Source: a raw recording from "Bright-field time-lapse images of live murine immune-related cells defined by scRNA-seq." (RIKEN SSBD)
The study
Single live mouse cells were filmed, then isolated by an automated cell picker and profiled by single-cell RNA sequencing, which gave each cell its type. One set covers three cell lines (T cell, leukemia, hematopoietic progenitor), the other primary blood mononuclear cells.

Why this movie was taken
It is one of many recordings pairing a cell's appearance over time with its sequenced type, not chosen for any event. This cell was assigned to the T cell line; the lines were imaged as a mixture (inferred from the file name). Greyscale bright field, one focal plane, 20x objective, no fluorescent marker; brightness is optical contrast and depends on focus. 30 frames, 1 min apart, 0 to 29 min. The crop is 32 x 32 µm, enlarged 4x from 100 x 100 pixels (0.08 µm per pixel as shown), so fine detail is limited. It appears to be re-centred on the cell each frame (inferred), so travel across the dish cannot be read. No treatment or control is recorded; medium, temperature and substrate are unknown.

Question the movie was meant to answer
What do the outline, size and internal texture of a single cell of this type look like over half an hour, and do they change?

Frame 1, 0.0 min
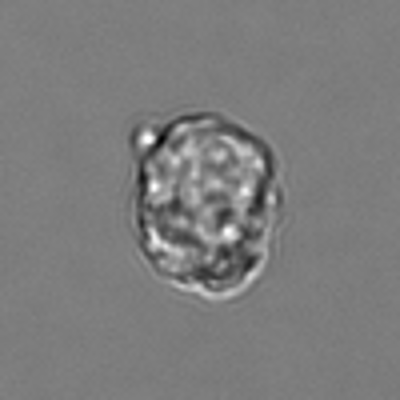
This is a single mouse T-lineage cell, a proliferating line rather than a resting blood lymphocyte, and at roughly 11 by 15 µm it has the size expected of a cycling lymphoblast. Such a cell normally holds a large nucleus within a thin cytoplasm of mitochondria, vesicles and ribosomes. Beneath its membrane, an actomyosin cortex sets the outline: tension rounds the cell, and where the cortex weakens or detaches, internal pressure can push out a bleb. Without a label, contrast comes only from refractive index and focus, so the movie tests how stable this outline and texture are over half an hour, before sequencing names the cell type.

The cell is slightly elongated and has a continuous, sharply bounded edge, so its membrane is probably intact. It has no spread lamella or clear uropod, suggesting weak adhesion and little polarised crawling at this moment. A small refractile sphere sits on one shoulder and a fainter bump on the opposite flank; these could be blebs, shed vesicles or attached debris, and only their behaviour over time can separate these. The coarse interior probably mixes granules, vesicles and nuclear texture, but no nuclear border is certain. One frame cannot tell a healthy, active cell from an early stressed one.

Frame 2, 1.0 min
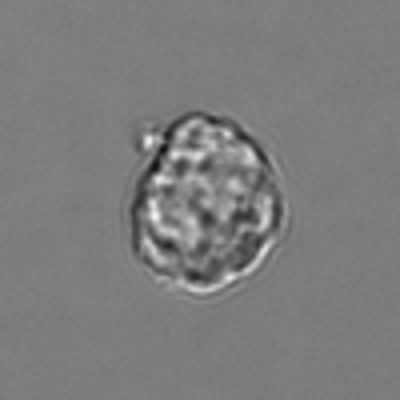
The cell is actively remodelling its cortex: within one minute it goes from a blunt, barrel-like outline to a pear shape, narrowing at the end near the refractile sphere and widening by about 1 µm across the opposite half. Length and projected area stay about the same, so cytoplasm has probably been redistributed rather than the cell swelling or shrinking. Uneven actomyosin tension, squeezing one end while the other yields, would do this in about a minute; a roll of a loosely attached cell could also contribute.

The faint bump on the flank is no longer distinct, and the cell edge now bulges smoothly there, so it may have been a small protrusion absorbed into the wider flank, or it may have left the focal plane. The sphere persists beside the narrowed shoulder with a faint link to it, which fits a necked bleb or a tethered vesicle or particle. The granular interior has also rearranged, but single organelles cannot be followed across this one-minute gap.

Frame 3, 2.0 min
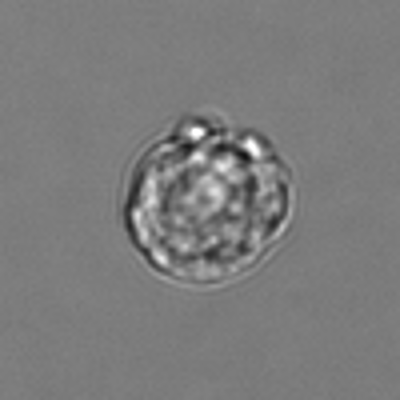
The cell has pulled in its narrow end and rounded up: the pear is now almost circular, about 13 µm across and slightly shorter than wide. Projected area changes little, so this again looks like cytoplasm moving within a roughly constant volume. Cortical tension could pull the cell into this rounder form, though a roll could show a similar outline.

Where the narrow end was, two refractile domes, each a few micrometres wide, now bulge from the surface. A dark arc runs beneath the second dome, where the body edge would be expected. This fits blebs: membrane lifted off a still-standing cortex by internal pressure. The refractile sphere is gone from its old shoulder position and may now be the first dome, moved by a roll or merged with the surface; a new bleb is equally possible.

Inside, a coarse, incomplete ring 7 to 9 µm across has emerged, possibly the nuclear border, although a focus change could also reveal it. The outer edge stays continuous, so nothing indicates rupture.

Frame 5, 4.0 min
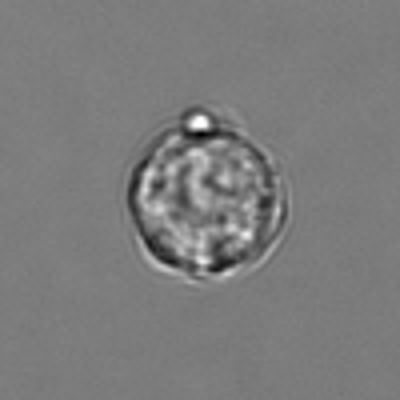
The cell makes and takes back blebs within about a minute while its body stays round. The dome beside the sphere has gone from its site by 3 min, when a broader dome stands farther round the flank over a dark crescent that is probably the old cortical boundary. By 4 min this dome has sunk to a thin rim. In other blebbing cells, actin and myosin reassemble under the lifted membrane and pull it back, which would fit this pace. The cell may have resorbed one bleb and raised another, or a single bleb may have travelled round the edge as the membrane detached ahead of it and was recaptured behind; one-minute sampling cannot decide.

The refractile sphere, nearly 3 µm across, keeps its place and now sits more clearly apart from the body. Outlasting the domes, it looks more like a necked bleb, vesicle or attached particle than an ordinary transient bleb. Its fixed position also argues against a simple in-plane roll. The inner ring has dissolved into coarse texture, weakening its reading as the nuclear border.

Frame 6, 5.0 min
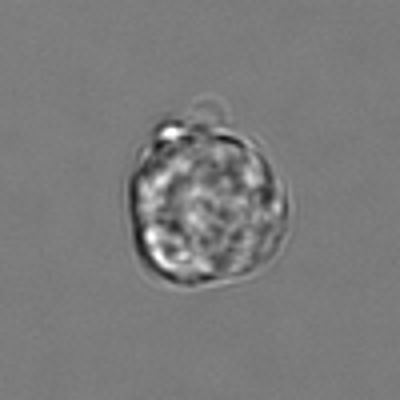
The cell is still blebbing, and its round body now loosens on one side. A pale, thin-walled dome about 3 µm wide stands clear beside the refractile sphere, where a fainter arc already ran close to the sphere from 2 to 4 min. It may therefore be a structure that has turned into profile rather than a bleb raised within the last minute. Its clear interior fits fluid with few organelles, though a bleb partly out of focus would also look pale. On the lower flank, the body bulges outward by just under 1 µm, with a bright band beneath the edge; local cortical relaxation could let cytoplasm push in there, but a tilt of the cell remains possible.

The sphere has shifted about 2.5 µm along the surface and now sits flatter against it, so my earlier argument from its fixed position no longer holds. The thin rim on the far flank has barely moved, however, so a rigid in-plane roll alone does not explain the shift. The sphere may be sliding with the membrane, being partly drawn in, or have been replaced by a new bleb. The body edge remains continuous.

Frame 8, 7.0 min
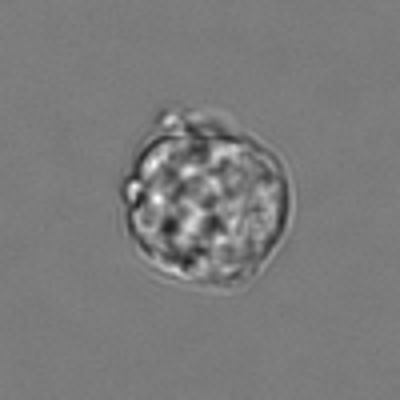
The cell keeps shifting where its cortex yields, then restores a nearly round body within a minute. The lower flank that bulged at 5 min is drawn in by 6 min while the opposite side pushes out, making an oblique oval about 13.5 µm across. By 7 min the cell is rounder again. Local contraction pushing cytoplasm toward a weaker region would explain this, though a tilt could contribute.

The pale dome keeps its place on the edge for these two minutes, but the part standing clear of the body falls from about 3 to 2 µm and blurs. Retraction under a regrown cortex would do this; so would the body tilting up over a dome that has not changed, or a loss of focus. The neighbouring sphere stands upright at 6 min, then becomes smaller and dimmer, so it may be deflating or leaving focus.

On the flank, tiny bumps appear in a notch at 6 min, followed by one refractile knob at 7 min, probably a new small bleb. Surface activity therefore isn't confined to the sphere's neighbourhood. The internal texture coarsens, but focus cannot be excluded.

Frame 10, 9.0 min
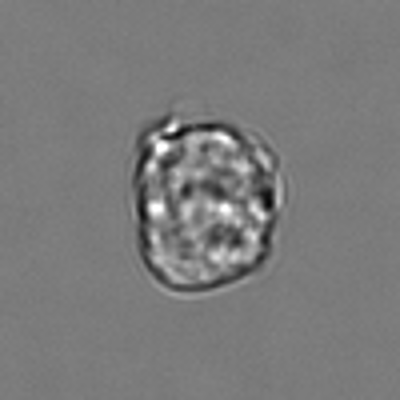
The cell passes from a round body through a lobed one to an upright barrel in two minutes, so its cortex is probably contracting unevenly around the whole perimeter. At 8 min both flanks carry shallow notches and corners; by 9 min these have largely smoothed out. Over the two minutes the cell narrows from about 13 to 11.5 µm and lengthens by about 1 µm. Projected area stays within about 5%, which fits squeezing or tilting without volume loss.

The flank knob has merged into the edge by 8 min, consistent with a small bleb retracted within a minute. The pale dome is clear and thin-walled again at 8 min, about 3.5 µm across, and remains as a faint trace at 9 min. It has stayed beside the sphere since at least 5 min, whereas blebs in other cells typically expand in 10 to 30 s and retract over 1 to 2 min (PMC4632591). A longer-lived necked bleb or attached vesicle, hidden and revealed by focus and tilt, now looks likelier than repeated retraction and reinflation. The sphere brightens, then lies against a shoulder that has risen around it, perhaps being drawn in.

New thin blisters line the opposite flank, so blebbing continues at fresh sites while the body edge stays continuous.

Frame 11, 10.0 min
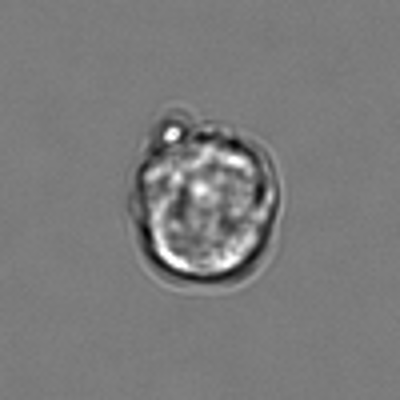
The cell pulls itself back from an upright barrel to a nearly round body, shortening from about 13.3 to 11.7 µm while its width holds near 11.5 µm. Cortical tension rounding a loosely attached cell would do this. Projected area falls by about a tenth, but the thicker edge and halo point to a focus change, so tilt or defocus explains this at least as well as water loss.

The sphere again stands clear of the body, bright and about 3 µm across with its dark rim, so my suggestion that it was being drawn in looks wrong. Its repeated return favours a lasting necked bleb, vesicle or attached particle. A thin pale arc now caps it, as if the pale dome and the sphere overlap in this view.

On the opposite flank, the separate blisters have become one smoother, shallow contour over a dark inner patch, perhaps membrane still lifted from its old cortex. Small beads line the edge near the sphere and a faint bump marks the near flank, so surface activity probably continues. The body edge shows no sign of rupture.

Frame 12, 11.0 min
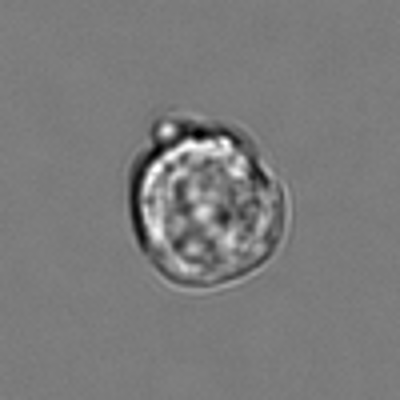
The cell yields on the flank away from the sphere, where a broad, low bulge about 5 to 6 µm across now swells out from a sharp notch. At 10 min this flank held a smooth contour over a dark patch; now granular texture reaches almost to a thin, pale edge. Cytoplasm with its organelles has probably flowed in where the cortex is weak, unlike the clear dome seen earlier.

Elsewhere the outline smooths: the irregular shoulder beneath the sphere becomes an even arc, and the faint bump on the near flank is no longer distinct. Tension there could help push cytoplasm toward the bulge. However, the thick dark border has switched from the end opposite the sphere to the sphere's side, so the cell may also have tilted.

The body regains about 1 µm in both width and length, which weakens water loss as the reason for the smaller area at 10 min. The sphere stays attached but dims, probably leaving focus. The body edge remains continuous.

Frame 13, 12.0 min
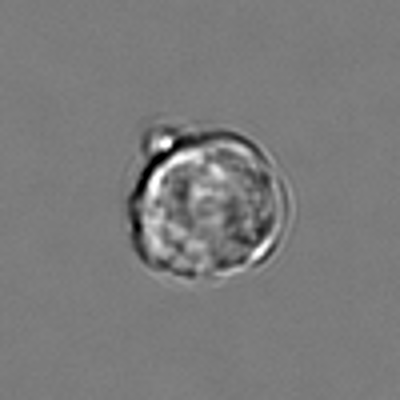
The cell evens out the notched flank within a minute. The bulge's outer edge holds its place while the neighbouring surface toward the sphere pushes out and fills the notch, so the bulge blends into a rounder body rather than collapsing. Evening of cortical tension could do this, with a slight roll as an alternative.

Along that flank, granular texture now stops at a sharp inner line, leaving a clear crescent about 1 µm wide beneath the outer edge. The membrane may have lifted there, or a cortex may be re-forming inside it and holding organelles back; a defocus fringe could look similar. Either way, my suggestion that organelles had flowed into the bulge is less secure.

The opposite flank gains a tiny bump, and the lower edge turns slightly ragged, possibly small new protrusions. The sphere brightens again beside the body, supporting a focus change rather than deflation for its earlier dimming. The body shortens by about 1 µm from the sphere's end to the opposite end and its projected area dips slightly, which contraction, tilt or focus could each explain. There is no sign of rupture.

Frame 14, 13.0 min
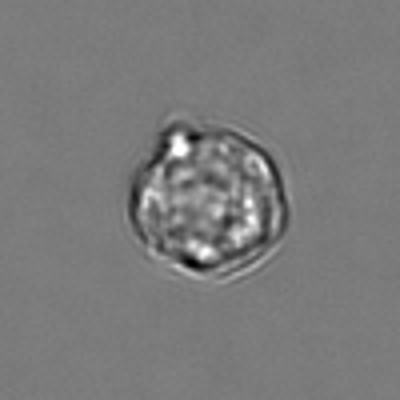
The cell's outline turns from round to angular, with straighter sides and a blunt point opposite the sphere, while overall size barely changes. Local cortical contraction is probably flattening parts of the edge and shifting cytoplasm, rather than the cell losing volume.

The clear crescent persists on the far flank and now continues around the lower side, where a nearly straight inner line lies about 1 µm inside a thin outer contour. Membrane lifted from a taut cortex would look like this, and its persistence despite changed edge contrast weakens the pure defocus explanation, although the outermost line may still be a fringe.

The sphere has moved slightly inward, and the dark band that separated it from the body is gone; the body edge now runs up over it as a peaked shoulder. This could be a necked bleb being drawn in, or a particle overlapped as the cell tilts. It stood clear again after a similar merger at 9 min, so absorption isn't established. The sharper, brighter granules probably reflect focus more than organelle change.

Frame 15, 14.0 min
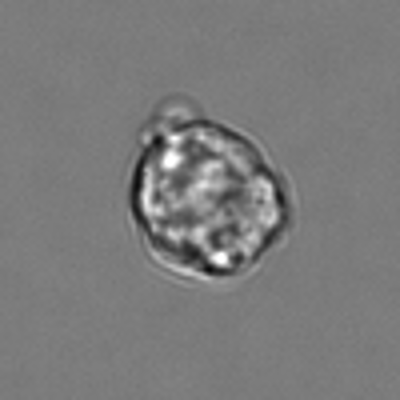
The cell has turned so that a pale dome again stands in profile where the sphere used to be. Thin-walled, about 4 µm wide and 2 to 3 µm high, it sits outside the body edge, with a much smaller bump beside it. A faint arc already capped this spot at 13 min, and a similar dome stood beside the sphere at 5 to 9 min, so this is more probably the same long-lived necked bleb or vesicle than a newly raised bleb. The small bump may be a fresh one. The dark edge is interrupted beneath them, which fits an opening through a weak stretch of cortex, though this could also be an optical gap.

The bright spot at the sphere's site lies about 1 µm farther inside the body outline. The sphere may have been drawn in, or the cell may have tilted over it. An equally bright granule lies at the opposite end of the cell, so brightness alone does not identify the spot as the sphere.

On the far flank, the clear crescent has closed and granular texture again reaches the edge in a low bulge below a shallow notch, as if the cortex there had been rebuilt or had yielded again. A pale band now follows the other part of the lower edge, so the crescent was transient or partly a focus fringe. Body size holds near 12 µm.

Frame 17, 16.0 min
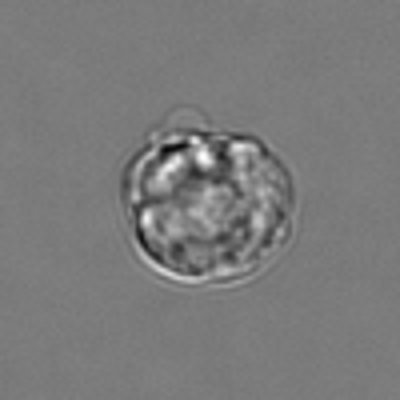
The cell first rounds up, then lets its cortex yield on both flanks. By 15 min the angular sides and notch have smoothed into an even outline. By 16 min the body has widened by 0.5 to 1 µm to about 13.5 µm while its height stays near 12 µm. On the flank near the dome, a broad, low bulge has risen outside a bright inner line and ends at a dark crease, which fits membrane lifting from a cortex left behind. On the opposite flank, granules lie outside a similar inner arc, so cytoplasm has probably moved in there. The thinner edge shows that focus also changed, so flattening or tilt could account for part of the widening.

The dome rounds to about 3 µm, then grows paler while keeping nearly the same width, which fits a lasting necked bleb or vesicle passing out of focus better than one collapsing. It is probably not the refractile sphere: a pale dome stood beside that sphere at 5 to 8 min, so the two are separate structures. The sphere has no clear profile of its own now, and the bright spot just inside the body edge may be it, overlapped by the tilted cell.

A smoother central zone, partly bounded by dark arcs, may be the nucleus.

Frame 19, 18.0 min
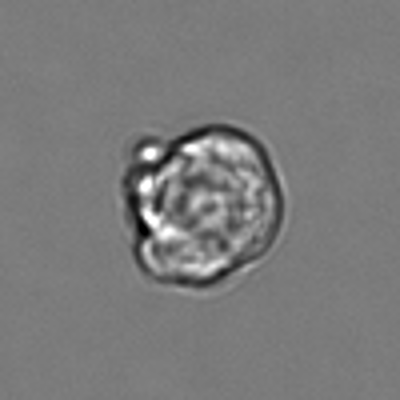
The cell now concentrates its surface remodelling on the flank next to the sphere. By 17 min the broad bulge there has gone, leaving a thin, angular projection about 2 µm long, perhaps wrinkled membrane from a collapsing bleb or a small actin-driven ruffle. By 18 min a dark-edged lobe with a bright interior stands there, ending at a deep notch. Cytoplasm may have filled a new bleb while the cortex stayed taut at the notch, though a tilted fold could look similar.

The body first narrows to about 12 µm and lengthens to nearly 14 µm, then shortens and becomes lobed, so uneven contraction again reshapes it without clear volume loss. The clear crescent along its lower edge lasts only one frame, and focus changes with it.

The sphere again stands out beside the body as a compact, refractile structure, so it was probably hidden behind the tilted edge from 14 to 16 min rather than absorbed. A thin pale arc caps it, as at 10 min, which suggests that the pale dome still lies beside or behind it. The sphere has shifted round the edge toward the lobe by about 1.5 µm, suggesting partial rolling or sliding membrane. The body edge shows no sign of rupture.

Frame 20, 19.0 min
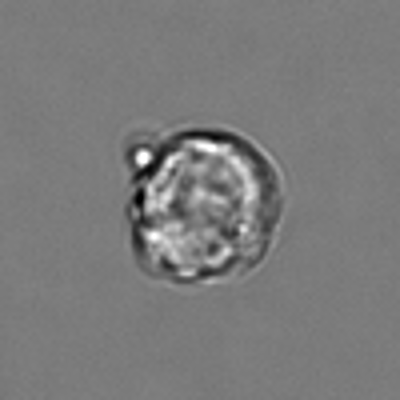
The cell takes back most of the lobe beside the sphere and evens out its outline, going from lobed to nearly round at about 12 µm. Its projected area falls by about a tenth as the lobe goes; since focus changes in the same minute, this is not good evidence of volume loss. Where the lobe stood, only a broken dark edge and a blister about 1 µm wide remain, and the deep notch below has nearly filled. Renewed cortical contraction could retract a bleb this fast, though a tilt could hide part of it.

On the far flank, coarse texture now stops at a bright inner arc, leaving a darker, mostly smooth crescent about 2 µm wide inside a thin outer edge. A fainter margin borders the lower near flank. The membrane may have lifted there, or an organelle-poor cytoplasmic rim may have come into view; edge contrast changed too, so defocus remains possible. The smoother centre again hints at a nucleus, without a definite border.

The sphere stays compact and stands slightly farther from the body, so it has outlasted its neighbouring lobe, as a vesicle, attached particle or necked bleb might.

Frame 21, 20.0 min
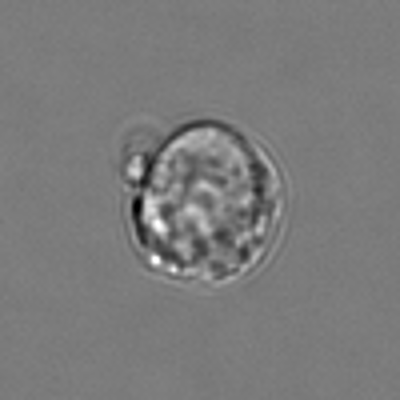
The cell smooths its cortex and draws out into an egg shape, lengthening by almost 1 µm to about 13 µm while its width holds near 12 µm. The blister beside the sphere has gone and an even, dark edge runs there, so the last of that lobe was probably retracted. Tightening around one end could push cytoplasm lengthwise, though a tilt would look similar.

On the far flank, a dark line continuous with the body edge now runs inside a pale crescent just over 1 µm wide. This favours membrane lifted from a standing cortex over simple defocus. Granules reach almost to the outer edge lower down, so that part may have refilled.

Coarse granules are most conspicuous in the half away from the smooth, rounded end, perhaps because the nucleus lies toward that end. Curved bands now cross the formerly smoother centre, however, weakening my earlier central placement.

The sphere moves about 1 µm farther round the edge, dims and loses its compact form. The faint arc beside it is probably the pale dome, which has travelled round the edge in the same direction since 17 min; membrane flow or a partial roll would carry both.

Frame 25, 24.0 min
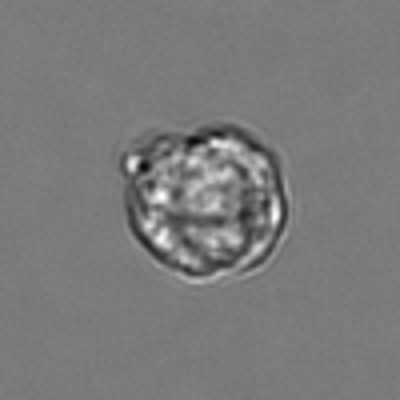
The cell keeps blebbing while it squeezes itself from an egg into an angular body, then rounds up again. Its long axis shortens by about 1 µm and its width grows by about as much, so uneven cortical contraction has probably redistributed cytoplasm; tilt may add to this.

By 22 min a low, thin-edged bulge stands on the lower near flank outside a dark inner boundary. At 23 min a bulge lies closer to the sphere, and by 24 min that flank is an even arc, as if membrane had lifted and been recaptured. The long far-flank crescent still present at 21 min is replaced at 22 min by a short, bright blister outside a dark line; another crescent lies lower at 24 min, so detachment seems to change sites.

The sphere is compact again at 21 min, about 2 µm farther round the edge, then moves back and ends as a smaller bright spot beside a new granular lobe. The pale dome stays next to it as a thin ring until 23 min, and at 24 min only a faint arc shows outside the lobe. Their joint shift fits sliding membrane or a partial roll.

The inner arc at 22 min gives way to a straight dark band at 24 min, too briefly seen to identify as nuclear or mitotic.

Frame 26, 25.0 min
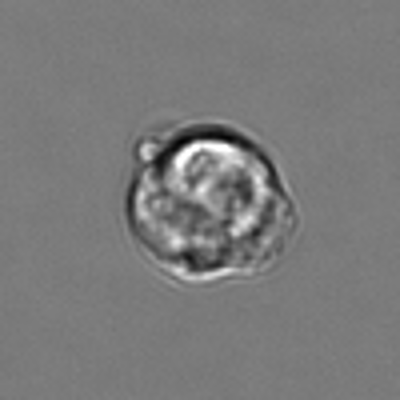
The cell lets its cortex yield on the lower far flank while taking back the granular lobe beside the sphere. At 24 min that flank held a clear crescent inside a dark edge; now it bulges about 1 µm farther out, with granules up to a thin, broken-looking margin and a shallow notch at its lower base. Membrane probably lifted first, and cytoplasm then flowed into the gap, though one-minute sampling cannot show the flow. The weak margin could be thin, cortex-poor membrane or lie out of focus, so it isn't evidence of rupture.

Where the lobe stood, a smooth, heavy dark edge now runs, fitting retraction under renewed tension. This edge faces a bright rim on the opposite side, however, so tilt or focus may exaggerate the change.

The sphere is compact again, about 1.5 µm farther round the edge, so its smaller size at 24 min was probably not deflation. The straight dark band has vanished, weakening any mitotic reading, and a bright curved inner boundary replaces it, possibly nuclear but equally a focus effect.

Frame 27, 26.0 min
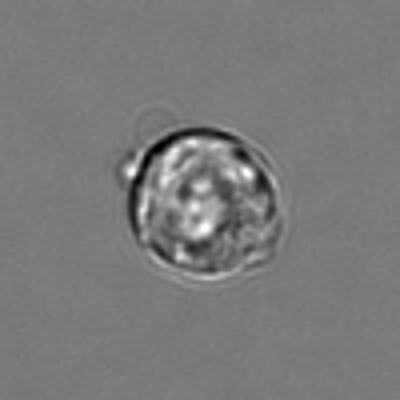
The cell takes back most of the bulge on its lower far flank and returns to a nearly round body about 12 µm across. That flank moves inward by about 1 µm, leaving a small, wrinkled flap with granules near its base. A dark edge now runs down to the flap, consistent with a cortex rebuilt under the bulge and contracting, though tilt or focus could account for some of the apparent shrinkage. Higher on the same flank, a thin outer line stands just outside a broken dark boundary, perhaps membrane newly lifting there.

Near the sphere, the very pale, thin-walled dome is clear again, a little over 3 µm wide, after showing only as a faint arc a minute earlier. Its size matches the dome seen on and off since 5 min, so it is probably the same structure. Its near-background contrast fits a fluid-filled bleb or vesicle with few organelles. The sphere lies separately, about 2 µm farther round the edge, so dome and sphere are distinct here, as they were at 5 to 8 min.

The bright curved boundary inside has given way to a central cluster of bright granules, so it is not reliable evidence of a nuclear border.

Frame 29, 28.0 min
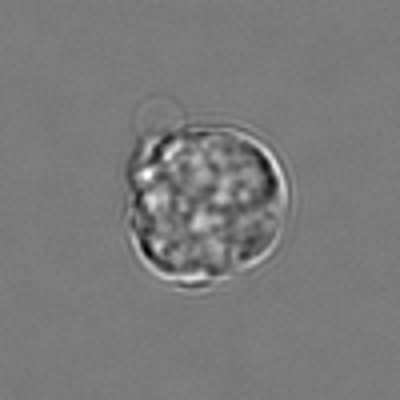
The cell pushes its lower far flank out again, then spreads the change around a rounder body, so the site retracted at 26 min has probably stayed mechanically weak. At 27 min a dark-edged bulge with a bright interior stands there below a shallow notch, and the outline turns angular. By 28 min the bulge has merged into a smooth arc and the body is about 12.5 µm across. A heavy dark boundary higher on that flank fades out where granules reach a thin outer edge, as if cytoplasm had moved past a gap in the cortex, though focus changed too.

Beside the sphere, the cell raises a narrow projection that becomes a lobe outside a dark inner line, engulfing the sphere's outline; overlap by tilt is possible. A shallow blister also caps the lower edge.

The pale dome, barely traceable at 27 min, returns as an almost complete circle about 3.5 µm wide, standing farther out. This favours a necked bleb or attached vesicle over a broad-based bleb, and its low contrast suggests few organelles. Its unchanged width across a frame in which it nearly disappears also favours focus or tilt over deflation.

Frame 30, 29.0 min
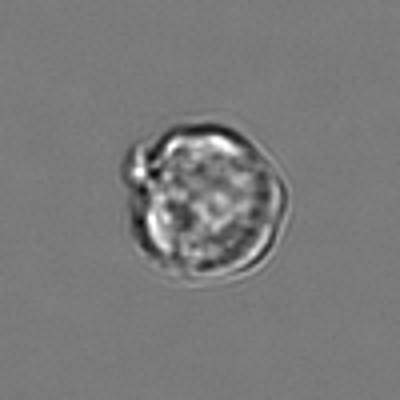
The cell retracts most of the lobe beside the sphere and keeps its body about 12 µm across. A projection roughly 2 by 3 µm remains, with a bright spot at its base and a dark notch separating it from the body. The spot is probably the sphere, so my suggestion that the lobe engulfed it now looks like overlap or brief covering.

On the lower far flank, granules stop at a bright line inside a smooth dark-edged rim about 1 µm wide, as if membrane had lifted again or cortex were re-forming. The flank above straightens toward a blunt corner, probably under uneven tension. The lower blister is gone. The pale dome is no longer visible either, but edge contrast changed and it has faded and returned before, so defocus or overlap is at least as likely as shedding or resorption.

Over 29 minutes, the cell repeatedly reshapes and blebs without fragmentation or visible rupture. Its projected area ends 7 to 8% below its start, less than its largest one-minute changes, so lasting shrinkage is not established. Weak adhesion or mild stress could explain the blebbing, and early apoptosis cannot be excluded. Texture changes remain inseparable from focus.

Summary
A thin actomyosin cortex under the membrane sets this unattached T-line cell's outline. Where the cortex weakens or detaches, internal pressure can push out a bleb, which rebuilt cortex can pull back; in other cells this takes 10 to 30 s out and 1 to 2 min back (PMC4632591). Here the mechanism is inferred, since nothing is labelled.

The cell began elongated, about 11 by 15 µm (0 min), became pear-shaped (1 min) and rounded to about 13 µm (2 min). Its outline then kept changing: barrel-shaped at 9 min, round at 12, angular at 13, egg-shaped at 20 and about 12 µm across at 29. Bulges and lobes rose and sank, often within one to three minutes, at 2 to 4 min beside the sphere and on the far flank, at 16 to 19 min beside the sphere and at 22 to 29 min on both flanks. Clear crescents suggested membrane lifted from cortex at 12 to 13, 19 to 21 and 24 min. Two structures outlasted these: a refractile sphere and, beside it, a pale thin-walled dome about 3.5 µm wide, traceable from 2 to 28 min. The cell neither spread nor crawled recognisably, and it showed no division or rupture. Tilt and focus may account for some changes.

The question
The movie answers it partly. The outline clearly changes: this cell is rounded but restless, switching between elongated, round, angular and lobed forms within minutes (0 to 2, 7 to 10, 12 to 13, 16 to 20 and 24 to 29 min). Size is nearly stable: the body is mostly 12 to 13 µm across. Projected area scatters by 4 to 6% and drifts down by perhaps 5 to 8% over the half hour, too little to separate from focus and tilt. Volume cannot be measured from one plane. Internal texture stays coarse and granular, but its changes follow focus and no nuclear border persists, so that part is unanswered. Among three other cells of the T line in the same dataset, two reshaped about as much from minute to minute (outline overlap 0.86 and 0.90, against 0.88 here) and one less (0.94), as did one leukemia cell (0.94). Restlessness is therefore not unique to this cell, but so few cells cannot show what is typical.

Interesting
1. Bulges recur on the lower far flank, where one retracted at 26 min and reappeared at 27, and on the flank beside the sphere at 16 to 19 and 24 to 29 min. The cortex may have lasting weak sites. Confidence is moderate for recurrence, low for fixed sites because the cell may roll. Imaging labelled actin and membrane in 3D, with and without myosin inhibition, would test this.

2. The pale dome lasts about 26 min at nearly constant width, far longer than an ordinary bleb cycle, and fades and clears with focus and tilt. Dome and sphere are seen side by side at 5 to 8 and 26 min, so I am fairly sure they are distinct. Between 17 and 21 min both travel round the edge together, then come partly back, so the membrane may slide or the cell partly roll. Either could be a necked bleb, a vesicle or an attached particle. Membrane dye and photobleaching of a cytoplasmic reporter would show whether they connect to the cell.

3. Sustained blebbing with little or no shrinkage may reflect weak adhesion, mild stress or early apoptosis. In mouse T cells, partial loss of the actin nucleator Arp2/3 lowers cortical tension and is enough to cause blebbing (PMC7028084), so a weak cortex alone is another possibility. Confidence in the cause is low. Annexin V with a viability dye, adhesive versus non-adhesive substrates, and stress and actin-regulator genes in the paired transcriptome would help separate these.

